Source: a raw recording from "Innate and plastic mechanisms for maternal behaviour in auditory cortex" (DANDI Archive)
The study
Virgin female mice can learn to retrieve isolated, calling pups while co-housed with a mother and litter. The authors imaged calcium in excitatory or inhibitory neurons of the auditory cortex during pure tones, recorded pup calls and calls morphed in tempo, to ask how much sensitivity to pup calls is innate and how experience and oxytocin shape it.

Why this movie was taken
It is one of many recordings. NV32 (C57BL/6), initially naive, was tested for retrieval every 12 h and imaged at baseline, first retrieval, and 24 and 48 h later; this is the 24 h session, with pure tones. In vivo two-photon imaging; one grey panel shows a calcium indicator (type not recorded) in excitatory neurons, brighter as calcium rises with firing. 232 frames, about 0.26 s apart, 0 to 59.14 s, excerpted from raw frames 1004-1237 of 1450. Tone times and frequencies are not given; scale not recorded. A 3-frame running mean (0.8 s) blurs fast onsets; slight smoothing, fixed contrast, gamma 0.7, enlarged 1.5-fold; possibly rotated or mirrored. The archive made no motion or bleaching correction; the session name ('turbo_align') suggests the depositors may have aligned the frames, which is unconfirmed. The excerpt was not chosen for its content and may be uneventful.

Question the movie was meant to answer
Which excitatory neurons, if any, change in brightness while pure tones are played, when, and how often?

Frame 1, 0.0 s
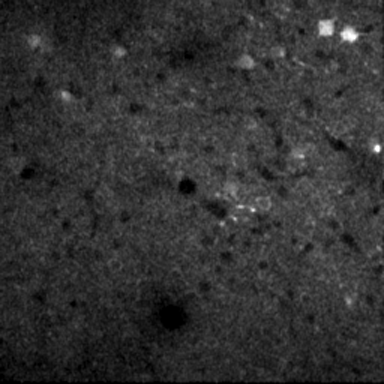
This is a patch of auditory cortex in a living female mouse, 24 h after she first retrieved a pup. Its excitatory neurons carry a calcium indicator: spikes open voltage-gated calcium channels, calcium enters the soma and dendrites, and the indicator brightens, then fades over roughly a second as calcium is pumped out or buffered. Sound reaches these cells through the thalamus and local recurrent connections, while inhibition usually keeps their firing sparse. The tones test which cells respond, and how reliably; tuning cannot be read here because tone times and frequencies are unknown.

At the start most somata barely stand out from the diffuse glow of neuropil, the mesh of labelled dendrites and axons, as expected if most cells are near resting calcium. One soma near the centre shows as a faint ring around a dim nucleus, typical of an indicator kept out of the nucleus. Beside it, bright beads and short threads are probably dendrite or axon segments. A neighbouring pair of cells is bright throughout; they could be firing, but strong expression or indicator filling the nucleus in unhealthy cells would look the same until their brightness changes. The round and elongated dark gaps are probably blood vessels, with the smallest possibly unlabelled cell bodies.

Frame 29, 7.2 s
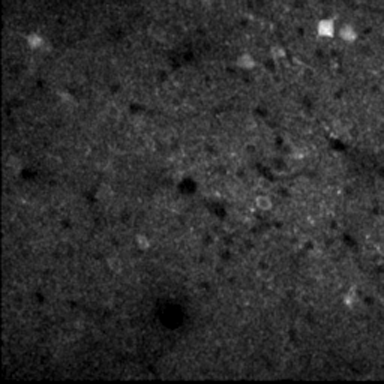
Single neurons and fine processes are signalling briefly and at different times while most of the patch stays quiet, as expected of sparse cortical firing. A neuron between the round central vessel and the large one probably fires: its soma is lost in neuropil at 5.9 s, peaks near 6.7 s and has lost about half of that signal by 7.2 s, while the surrounding tissue holds still. The beads beside the ring-shaped soma mostly fade within 1.3 s, so their brightness was a calcium transient ending; one bead brightens again and stays lit to about 5 s. Near 4.9 s three separate puncta beyond that soma light together, then fade by 5.9 s and are nearly gone by 7.2 s. Their shared timing suggests branches or boutons of one neuron crossing the focal plane, its soma lying elsewhere, though several cells driven by one input would look similar.

Both cells of the bright pair are probably active rather than just overfilled. The outer cell loses more than half its signal by 3.8 s, brightens again near 5.6 s and dims once more; the inner one peaks near 2.6 s and 6.1 s, falling by about a third by 6.9 s. Two initially bright somata on the opposite side and a compact spot at the tissue edge fade over the first 3 s. Without tone times, none of this can be called evoked.

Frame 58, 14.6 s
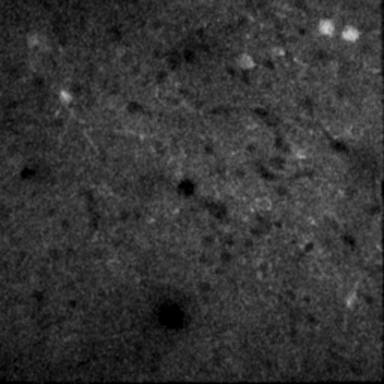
A neuron on the side opposite the bright pair fires strongly, probably in a burst. Its soma is barely above neuropil at 7.2 s and begins to rise at 9.7 s, then flares by 10.8 s, peaks near 11.8 s and decays through 13.3 s, remaining well above its starting level at 14.6 s. Several closely spaced spikes would load calcium faster than pumps clear it, giving this abrupt rise and slow fall. The surrounding tissue keeps its structure through the rise, so movement is an unlikely cause.

The bright pair also signals: the outer cell peaks near 8.2 s, then rises again in the same half second as the flaring neuron and stays high to about 12.5 s; the inner cell joins by 10 s, with processes visible at 10.8 s, and both dim by 14.6 s. This overlap could reflect shared input but does not show a shared tone drive. A soma in the corner beyond the flaring neuron brightens more modestly, peaking near 9.0 s. The neuron between the central and large vessels has faded by 8.4 s, scattered beads flash separately at 10.8 and 12.0 s, and a ring-shaped soma near the edge on the pair's side brightens for about a second around 13.8 s, its dark nucleus still excluding indicator. The pair's rounder outlines and newly visible threads at the end suggest a small focal shift beginning.

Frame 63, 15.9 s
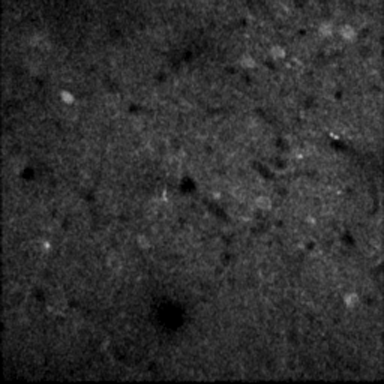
The bright pair is probably still clearing calcium while the brain moves slightly through the focal plane, so only part of the dimming here is movement. Between 14.6 and 15.9 s the two cells lose about two-thirds of their signal, continuing a decline that began around 12.5-13 s. The triangular soma near them loses about a third over the same interval, which gives a rough measure of what defocus alone can do; the rest fits calcium being pumped out after the earlier firing. The neuron opposite the pair hardly dims, although its threads vanish and its soma becomes a plain oval.

The movement itself is clear in the anatomy. The ring-shaped soma loses most of its outline at 15.9 s, an edge cell on the pair's side loses its process and shows a rounded body, and small vessel gaps shrink, shift or appear. Calcium entry changes brightness, but it cannot redraw vessels. Breathing, licking or a body movement could cause such a shift.

New beads beside a vessel appear by 15.6 s, a lone bead brightens from 15.4 s, and a forked process emerges near the central vessel from 15.1 s. These could be calcium transients in neurites, or neurites newly brought into focus. The ring-shaped soma shows no clear response.

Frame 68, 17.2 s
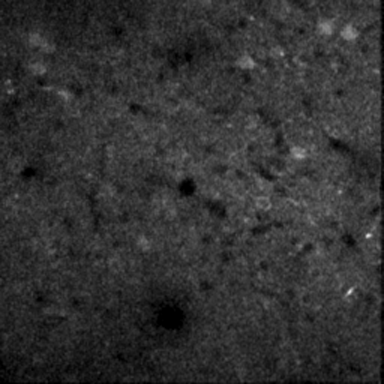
The tissue settles into a new focal position while earlier transients finish decaying. Most of the change falls between 16.4 and 16.9 s. The edge cell on the bright pair's side swaps its rounded body for a bright slanted process, and the ring-shaped soma sharpens into an outline with a darker centre, as expected if the plane again cuts through its nucleus. Elongated vessel gaps emerge below it. The displacement is only partly reversed, because the small vessels and somata still do not match their arrangement before 14 s.

The bright pair brightens slightly as focus improves, but reaches only about half of its level at 14.6 s, and then dims again. That supports calcium clearance, with defocus adding a brief extra dip. The neuron opposite the pair also keeps fading through 17.2 s, while a thread reappears beside its shrinking soma.

The beads beside the vessel, the forked process and the lone bead fade over the same interval, so they were probably mostly neurites briefly brought into focus rather than calcium transients. A soma filling in around a bead from 16.6 s, and a new bright bead with a thread near the edge, are equally ambiguous. They would need to brighten while their surroundings hold still to count as responses.

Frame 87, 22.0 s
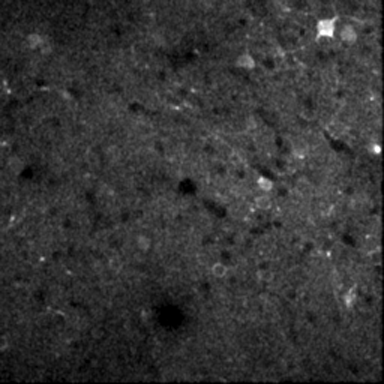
Three excitatory neurons probably fire in succession. The neuron between the central and large vessels goes first, rising from 17.7 s to a modest peak near 18.4 s. A soma wedged between a small vessel and the ring-shaped cell follows: near neuropil at 17.9 s, visible at 18.4 s, already strong by 18.9 s while its ring-shaped neighbour keeps its outline, and brightest around 20.2 s. The tissue shifts briefly near 20.5 s and the ring blurs, but most of the rise precedes this. A rise lasting about 2 s suggests repeated spikes, and the darker centre at the peak indicates a nucleus still excluding indicator. It then fades smoothly to about a third by 22.0 s.

As that cell decays, the inner cell of the bright pair emerges by 21.2 s and flares by 22.0 s, filling the bases of its dendrites, while its partner changes little. It had sunk nearly to neuropil level at 20.7 s, so a high resting fluorescence cannot explain its brightness. A compact spot at the tissue edge flares over the same second. The tissue is returning to its position before 14 s at this time, but a more than tenfold rise in one cell of a pair is not a focus effect. The staggered peaks argue against one brief shared drive, and none can be tied to a tone.

A long neurite visible only around 17.9–18.7 s, and a small ring-shaped soma clear at 22.0 s, could still reflect focal drift.

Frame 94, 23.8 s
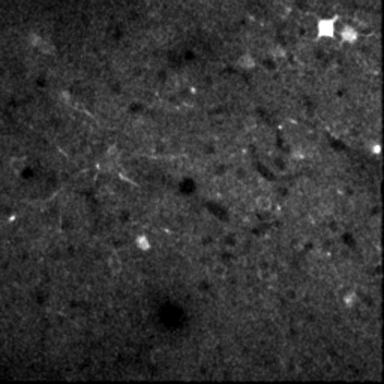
The neuron between the central and large vessels fires again, probably in a burst much stronger than its earlier ones. Its soma is faint at 22.0 s, brightens by 22.5 s while the tissue around it holds still, peaks around 23.0–23.3 s and is fading by 23.8 s. The fine threads around it at 23.0 s may be its dendrites, carrying calcium from back-propagating spikes.

The inner cell of the bright pair stays very bright, suggesting continued firing or slow clearance. Its partner brightens gradually through 23.8 s to about twice its level at 22.0 s, so the two may share input.

The wedged cell disappears along a smooth decay, losing about two-thirds of its calcium signal every two seconds, as expected from clearance without new spikes. A small ring-shaped soma beyond it is visible only from about 21.8 to 22.8 s; with most other structure unchanged, this may be a weak transient of its own. Processes radiating around a dim soma-like spot emerge from 23.3 s; they could be an active neuron's dendrites or ones newly in focus.

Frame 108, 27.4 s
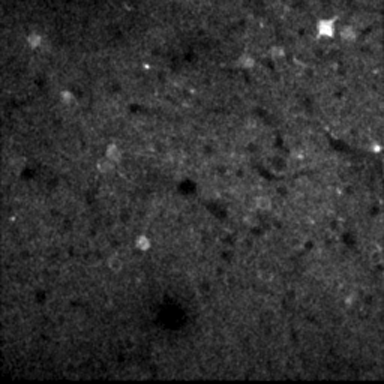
The neuron between the central and large vessels probably fires once more. Its transient decays from 23.8 s until the soma almost merges with neuropil at 26.9 s, then it brightens sharply by 27.4 s, about 4–5 s after its peak near 23 s. The surrounding tissue and the adjacent cell pair barely change across that jump, so focus cannot explain it. With its earlier transients near 6.7 and 18.4 s, this makes it the clearest repeated responder so far. It could follow a repeated tone or be spontaneous.

The bright pair separates: the outer cell fades from 23.8 s as calcium is cleared, while the inner one stays bright and is only slightly dimmer by 27.4 s, suggesting continued firing or slow clearance. The spot at the tissue edge stays bright too.

The radiating processes fade by 25.1 s, just as their soma-like spot brightens, and a second soma emerges against it by 26.1 s. Dendrites usually clear calcium faster than somata, but some threads partly return around 26.1 s, so focus may contribute. Two somata at the far side, the corner cell and the neuron that flared near 11 s, brighten modestly at different times, near 25.5 s and 26.4 s, probably through separate firing.

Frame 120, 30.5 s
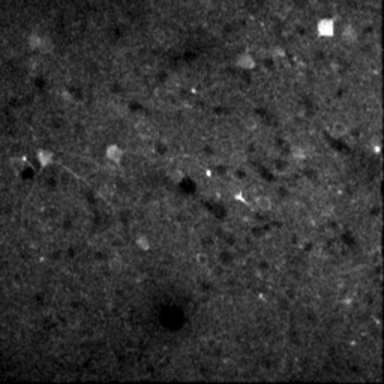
A neuron beside the small vessel at the far edge probably becomes active. Its soma is barely detectable at 28.7 s, appears by 29.2–29.4 s and brightens through 30.5 s, when a long, thin dendrite emerges from it. Calcium carried by back-propagating spikes would light the soma and dendrite together. A few ring-shaped somata change nearby, but the tissue as a whole keeps its structure through the rise, so firing explains it better than the cell body entering the plane.

Near the ring-shaped soma, a bead and a branched fragment appear faintly at 30.0 s and flare by 30.5 s while that soma stays dim. They are probably neurites of some other active cell.

The neuron between the central and large vessels peaks near 27.6 s and declines to 30.5 s, completing its transient. In the pair near it, one cell fills out and stays visible while its partner dims by 30.5 s, perhaps as its calcium clears. The bright pair's inner cell remains intense; because it was nearly dark at 20.7 s, this reflects sustained firing or very slow clearance rather than high resting fluorescence.

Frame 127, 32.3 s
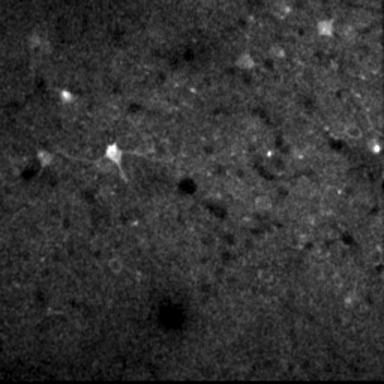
An excitatory neuron between the far-edge cell and the central vessel probably fires a strong burst. Its soma dims until 31.2 s, then flares with at least three dendrites by 31.7 s and peaks near 32.0 s, while the surrounding tissue keeps its structure. Back-propagating spikes would load soma and dendrites together like this. By 32.3 s the finer dendrites have lost about 40% of their signal while the soma has barely dimmed, as expected if thin processes clear calcium faster.

On the same side, the neuron opposite the bright pair that flared near 11 s fires again: it starts brightening around 30.7–31.0 s, is bright by 31.2 s and peaks near 31.5 s. Its earlier rise argues against perfectly synchronous firing, but both could still follow one sound. Here it fires without the outer cell of the pair, which had risen alongside it near 10 s.

The far-edge neuron and its dendrite fade gradually, which fits a decaying transient, although its neighbouring vessel changes outline. The bead and branched fragment are nearly gone by 31.7 s. The bright pair's inner cell loses half its signal between 30.7 and 32.3 s, so its long episode of firing is probably ending.

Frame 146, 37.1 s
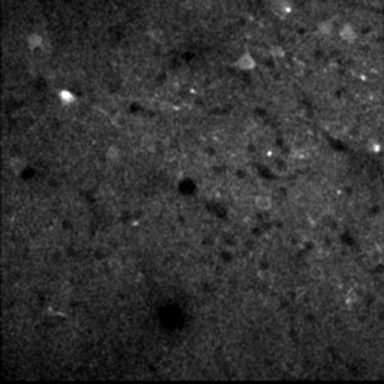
The neuron opposite the bright pair probably fires another burst, its third strong one after those near 11 and 31.5 s. It fades from 33.0 s to a faint remnant at 36.4 s, then flares by 37.1 s, about 5.5 s after its previous peak. The tissue barely changes across that jump, so focus explains little of it. A thin process lights beside it and is probably its dendrite, although the connection to the soma lies out of view.

The dendrite-filling neuron clears its calcium: its processes vanish by 33.0 s, while its soma lingers and nearly merges with neuropil by 37.1 s. This supports faster clearance in thin dendrites. A brief dip near 34.8 s need not mean new firing. The edge ring-shaped soma seen near 13.8 s brightens again around 32.5–33.3 s and fades slowly, so it is probably also a repeat responder.

A triangular soma nearer the bright pair also brightens by 37.1 s, along with several beads, perhaps from shared input. Within the pair, the inner cell sinks toward neuropil level and the outer one begins to brighten at 37.1 s, which reflects separate firing more likely than refocusing while nearby structure is steady.

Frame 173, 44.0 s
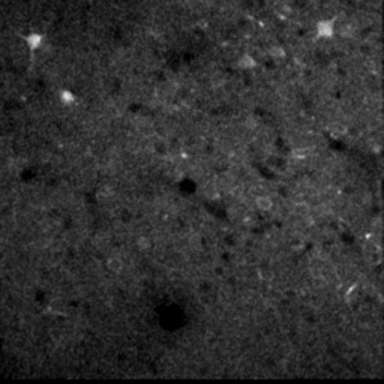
Two excitatory neurons probably fire bursts close together: the inner cell of the bright pair and a soma on the opposite side, in the corner beyond the soma that flared at 37.1 s. Both are faint at 41.7 s, then bright with dendrites by 43.0 s, as expected if back-propagating spikes open calcium channels in soma and dendrites. The tissue makes its sharpest shift so far just before this, near 42.5 s: the ring-shaped soma flattens and another ring appears nearby. But both neurons stay bright at 44.0 s, after the first ring has largely recovered and the second has gone, so focus alone is unlikely. A shared tone or network event could explain the near-coincidence, as could chance.

The outer cell of the pair fires earlier and alone, peaking near 37.9 s. It then fades to near its baseline by about 42 s and misses this event, supporting separate firing. Its burst begins within half a second of the one in the neuron opposite, as also happened near 10 s. That neuron stays bright through 41.7 s, suggesting continued spiking or slow clearance, and is dimmer by 44.0 s; its neighbouring process fades by 39.4 s. The corner soma also brightens modestly near 38.7 s.

A bead and an edge neurite brighten by 38.4 s while the ring-shaped soma barely changes, probably calcium transients. The neurite fades first, so they need not belong to one cell.

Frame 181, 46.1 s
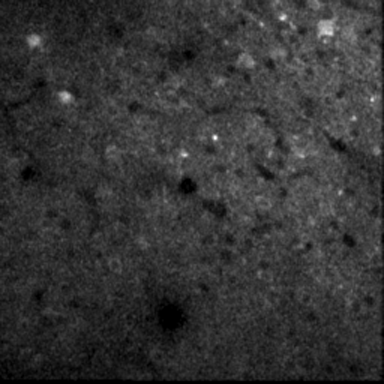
The two neurons that fired near 43 s stop bursting and clear their calcium. The corner soma loses its dendrites by about 44.5 s but remains visible at 46.1 s, again fitting faster clearance in thin processes. The inner cell of the bright pair dims until about 45.5 s, then partly brightens by 46.1 s without clear dendrites, so renewed spiking is possible but unproven. The soma that flared at 37.1 s fades until about 45.5 s and then levels off.

A neurite beside the central vessel probably carries a brief calcium transient. Its bead and a thin thread brighten by 44.8 s, then the thread disappears and the bead dims, while that vessel barely changes. A second bead farther along appears at 45.8 s and is bright by 46.1 s, as the first fades, so separate activation is likely.

Tissue movement complicates the rest: vessels near the ring-shaped soma change shape by 44.8 s, a branching vessel emerges near the fading somata by 45.3 s, and the ring blurs. New beads around the bright pair and far edge could therefore be active or newly in focus.

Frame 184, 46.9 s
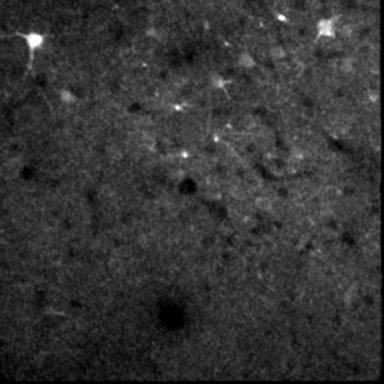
The corner neuron probably fires a second burst, about 4 s after its burst near 43 s. Its soma brightens from 46.3 s with one dendrite, a second dendrite joins by 46.6 s, and all are brighter at 46.9 s. The neighbouring soma that flared at 37.1 s keeps dimming, so a general brightening cannot explain this.

The inner cell of the bright pair also brightens modestly and extends short dendrites by 46.9 s, strengthening the case for renewed spiking. The same two neurons were active together near 43 s; repeated pairing makes shared input more plausible, but tone drive remains unproven.

Near the central vessel, a new bead flares from 46.3 s and the nearest bead strengthens, while the farther one dims as threads appear around it. A small soma-like spot toward the pair gains radiating processes. These may be calcium transients, but the branching vessel fades and another gap lengthens into a curve, so a focal shift contributes.

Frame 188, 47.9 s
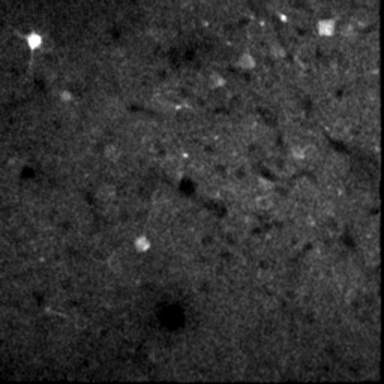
The neuron between the central and large vessels probably fires another burst. Its soma is lost in neuropil at 46.9 s, appears by 47.1 s and is still rising at 47.9 s, when it is roughly tenfold brighter. The tissue shifts modestly over the same second, but the triangular soma near the bright pair changes by only a few per cent, so movement explains little of this rise. A slightly darker centre suggests the nucleus still excludes indicator. A thin process running from the soma toward the central vessel lights at 47.4–47.6 s, then fades as the soma stays bright, again fitting faster clearance in dendrites. By position this is the cell active near 6.7, 18.4, 23 and 27.6 s, so its responses are irregularly spaced. It joins after the corner neuron and the inner cell of the bright pair.

Those two neurons are losing their dendrites but keep bright somata, as expected early in decay or if some spiking continues. The beads and threads beyond the central vessel also fade. However, the small soma-like spot becomes rounded and a ring-shaped soma sharpens, so refocusing contributes to some of these losses.

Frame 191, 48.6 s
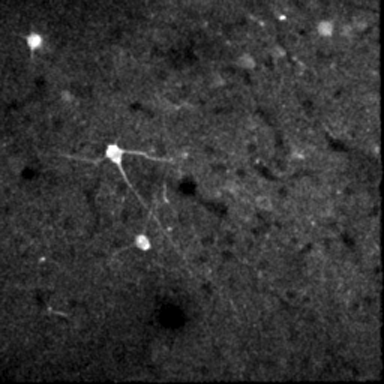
An excitatory neuron between the central vessel and the far-edge cell probably fires a strong burst. Its soma is a faint patch at 47.9 s, a rim around a dimmer nucleus with two clear dendrites at 48.1 s, and uniformly bright by 48.4 s, when a third dendrite is distinct. The tissue shifted slightly just before, but a nearly tenfold rise within half a second, filling the whole visible arbour, is far more than refocusing gives other cells. Soma and dendrites brightening together fits back-propagating spikes opening calcium channels throughout the cell, but frame averaging hides any spread between them. Its position and branching suggest the dendrite-filling neuron of 31.7 s, making this a probable repeat about 17 s later.

The neuron between the central and large vessels stays bright and regains a thin process by 48.6 s, suggesting further spiking, though refocusing could contribute. A short neurite also emerges between these two cells, its parent unclear. Meanwhile, the corner neuron's dendrites and the bright pair's inner cell keep fading. These staggered bursts fit a shared network episode, but a tone trigger remains unproven.

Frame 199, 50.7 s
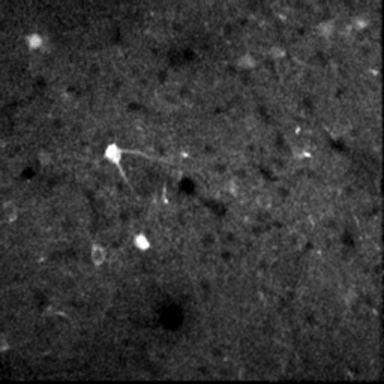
The dendrite-filling neuron partly clears its calcium, then probably fires again. Its dendrites lose about half or more of their signal by 49.4 s while the soma stays bright, again fitting faster clearance in thin processes. By 50.4–50.7 s the soma brightens and two dendrites partly return. The neuron between the central and large vessels also dims slightly, then gains about a third over the same interval. Soma and dendrites recovering together make renewed spiking plausible. However, a ring-shaped soma appears beside the second neuron from 50.4 s and another emerges at the edge. Their dark nuclei and simultaneous arrival suggest a focal shift, which could sharpen the bright cells too.

Two beads beyond the central ring-shaped soma flare by 49.4 s and remain lit at 50.7 s, well before the new rings appear, so they are probably active neurites. The corner neuron and the bright pair's inner cell keep fading, and the outer cell stays dark. A small body just beyond the outer cell brightens from 50.4 s; it may be an active neurite or another cell entering focus.

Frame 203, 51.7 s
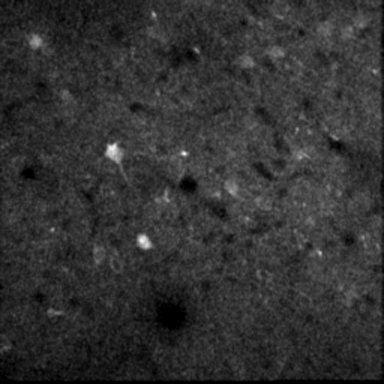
The two recently active neurons between the central vessel, the far edge and the large vessel dim together by about 40% between 50.9 and 51.7 s. Calcium clearance after their bursts probably contributes, but the corner neuron and the triangular soma are also dimming as the tissue moves, so the end of firing is not established. The dendrite-filling cell's dendrite toward the central vessel almost disappears by 51.7 s, while its other dendrite only thins and shortens. Uniform clearance should weaken both, so one is probably also tilting out of focus, unless the branches differ in calibre. A bead near the first dendrite's far end stays bright, so it probably belongs to a separate neurite.

The movement shows in the anatomy: the ring-shaped soma beside the second active neuron loses its outline as another ring emerges next to it from 51.2–51.5 s, and elongated vessel gaps widen near the central ring-shaped soma. That soma fills in slightly over the same interval, so this is not a convincing response.

The two beads beyond it fade, one by 51.2 s and the other later, suggesting their transients are ending. The small body beyond the pair's outer cell also loses its brief gain, which may have been refocusing.

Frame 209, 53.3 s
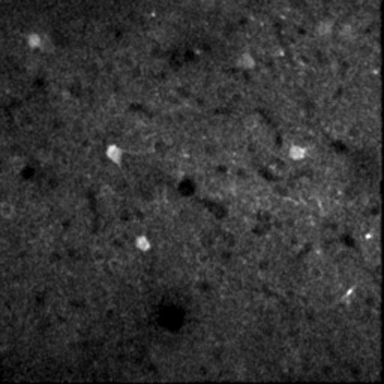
A neuron beyond the elongated vessel gaps from the central ring-shaped soma probably starts firing. At 51.7 s it is only a faint spot with short threads. A soma fills in at 52.5 s, as a nearby vessel changes shape, so its first appearance is partly cell body entering focus. It then roughly doubles its signal by 53.3 s while neighbouring structures hold fairly steady, which calcium entry explains better. Fine threads toward the far side of the tissue emerge by 53.3 s without a visible link to it.

A bead and a short neurite near the edge on that side also brighten steadily and stay bright, probably active processes revealed partly by the same shift, while another bead nearby fades.

The dendrite-filling neuron, the neuron between the central and large vessels, the corner neuron and the triangular soma all dip to about 52.2 s and brighten together by 52.7–53.0 s. Such a shared rebound across unrelated cells fits the plane returning better than renewed spiking. The dendrite-filling cell's surviving dendrite nearly disappears as a thin process toward the central bead sharpens; simple clearance would not swap them, so tilt contributes. Both neurons remain well above neuropil, so their calcium is clearing slowly or some spiking continues.

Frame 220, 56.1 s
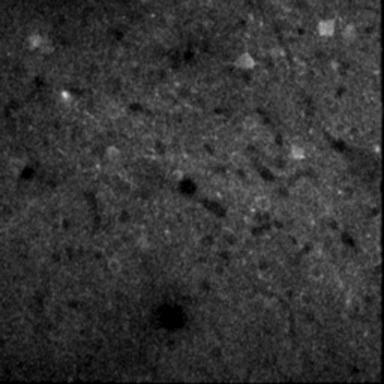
The network episode is winding down as individual cells stop bursting, while others start. The dendrite-filling neuron and the one between the central and large vessels dim together and smoothly, from bright at 53.3 s to a small remnant above neuropil by 56.1 s. The ring-shaped soma keeps its outline and the tissue is steady, so calcium clearance, with a time constant of roughly 1–2 s, explains most of this. The neuron beyond the elongated gaps peaks near 53.8 s with short processes, then decays, supporting the burst suggested earlier.

Near the central vessel, a bead with a long thread and a separate short fragment light by 53.8 s. The thread is gone by about 55.0 s and the bead follows, probably a transient in neurites of cells outside the plane.

The bright pair's inner cell probably fires again, brightening from 54.3 s and staying bright while its partner changes little. The neuron opposite the pair, lying between the corner and dendrite-filling neurons, also fires again: it rises from 53.8 s to a peak near 54.5 s, dips and climbs once more by 56.1 s. By position it is the cell that burst near 11, 31.5 and 37 s. The triangular soma brightens late, but a small ring-shaped soma emerging beside the central vessel suggests that refocusing contributes.

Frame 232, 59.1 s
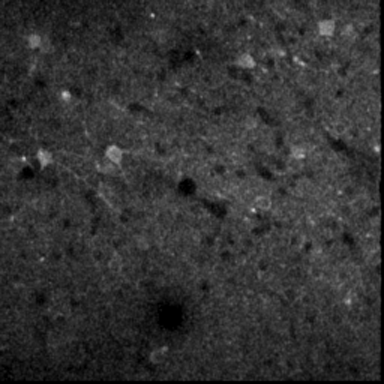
The far-edge neuron probably fires as the excerpt ends, and the dendrite-filling neuron may be starting to. The far-edge soma emerges beside its small vessel by 57.1 s, strengthens gradually and is distinctly brighter by 59.1 s. The dendrite-filling soma stays dim until 58.9 s, then nearly doubles in the last frame as fine processes emerge. This is still only a third of its level near 48–51 s, and no later frames show whether it grows. The ring-shaped soma sharpens and a ring beyond the large vessel appears, so refocusing contributes.

Earlier, threads around the dendrite-filling cell flare by 56.6 s and mostly fade by 57.6 s, while a second soma-like body fills in beside it. Some of them may therefore be that neighbour's dendrites. A neurite beside the triangular soma peaks around 57.1–57.6 s, then dims. The neuron opposite the bright pair, already rising at 56.1 s, peaks near 57.1 s with a thread beside it and fades, probably completing another burst, while the pair's inner cell dims.

Across the excerpt, sparse neurons burst repeatedly but irregularly, sometimes in overlapping groups. Whether tones drive them needs stimulus times.

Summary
In auditory cortex, thalamic and recurrent input makes excitatory neurons spike. Calcium then enters through voltage-gated channels, brightens the indicator and is cleared over about 1–3 s. Inhibition probably helps keep activity sparse. Here most somata stay near neuropil level while about ten neurons fire in irregular bursts. The bright pair fluctuates until about 12.5 s, then decays; its inner cell is nearly dark at 20.7 s and flares at 22.0 s, so it is active rather than overfilled. The neuron opposite the pair bursts near 11 s. The neuron between the central and large vessels fires near 6.7, 18.4, 23.0 and 27.6 s, the wedged soma near 20.2 s and the dendrite-filling neuron at 32.0 s. From 43 to 51 s activity clusters: the corner neuron and inner cell burst first, then the neuron between the vessels and the dendrite-filling neuron. The last two fade by 56.1 s. Brain movement shifts the focal plane for long stretches, about 14.5–21.5 s and 47–53 s, and most sharply near 42.5 s.

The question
The movie answers this partly. It shows which neurons brighten and when, but not whether tones cause it, because tone times are missing. The best-supported repeats are the neuron between the central and large vessels (6.7, 18.4, 23.0, 27.6, 48 and probably 50.5 s), the neuron opposite the pair (11, 31.5, 37–43, 54.5 and 57.1 s), the pair's outer cell (5.6, 8.2, 10–12.5, 23.6 and 37.9 s) and its inner cell (several times before 13 s, 21–31, 43.4, 47 and 55 s). The dendrite-filling neuron bursts at 32.0 and 48.4 s, probably again at 50.5 s, and perhaps begins at 59.1 s. The corner neuron bursts at 43.4 and 46.9 s, with smaller rises near 9, 25.5 and 38.7 s. The wedged soma and the neuron beyond the elongated gaps (53.8 s) each have one clear transient; the far-edge neuron peaks at 30.5 s and is rising at the end. The frames at 22.0, 37.1 and 48.6 s show several of these. Counts are minimums, since bursts may merge. The round vessels look the same even when small somata leave focus, so small ring-shaped somata are the better check on movement.

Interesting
1. Some neurons burst in overlapping pairs: the outer cell and the neuron opposite it near 10 and 37 s, the corner neuron and inner cell near 43 and 47 s, and the dendrite-filling neuron with the one between the vessels near 48 and 50.5 s. They may share input or belong to one network episode. Confidence is low, because each also fires without its partner and no pair's coincidence exceeds chance once all pairs are compared by shifting their time courses. In trained mice, about 5–7% of layer 2/3 auditory cortex neurons burst reliably to the learned sound [PMC7459331]; whether these cells resemble them needs stimulus times. Correlations across all trials and silence, after motion correction and with shuffled controls, would test this.

2. Dendrites fade before somata. After 32.0 s dendrites halve in about 0.4 s and the soma in about 0.8 s; after 43.3 s the corner neuron's dendrites halve in about 0.4 s and its soma in nearly 2 s. Thin processes probably clear calcium faster. Confidence is moderate; focal tilt explains part of the fading at 51.7 s. Fast volumetric imaging with a calcium-insensitive second fluorophore would separate the two.

3. Isolated beads and threads flash while nearby somata stay dim, as near 4.9 and 49.4 s; one bead beside the ring-shaped soma lights at least five times while that soma never clearly responds. They may be axonal boutons or dendrites of active cells outside the plane, or local dendritic events. Confidence is low for any one source. Sparse labelling with volumetric imaging could trace their parents, and blocking NMDA receptors locally could test dendritic events.

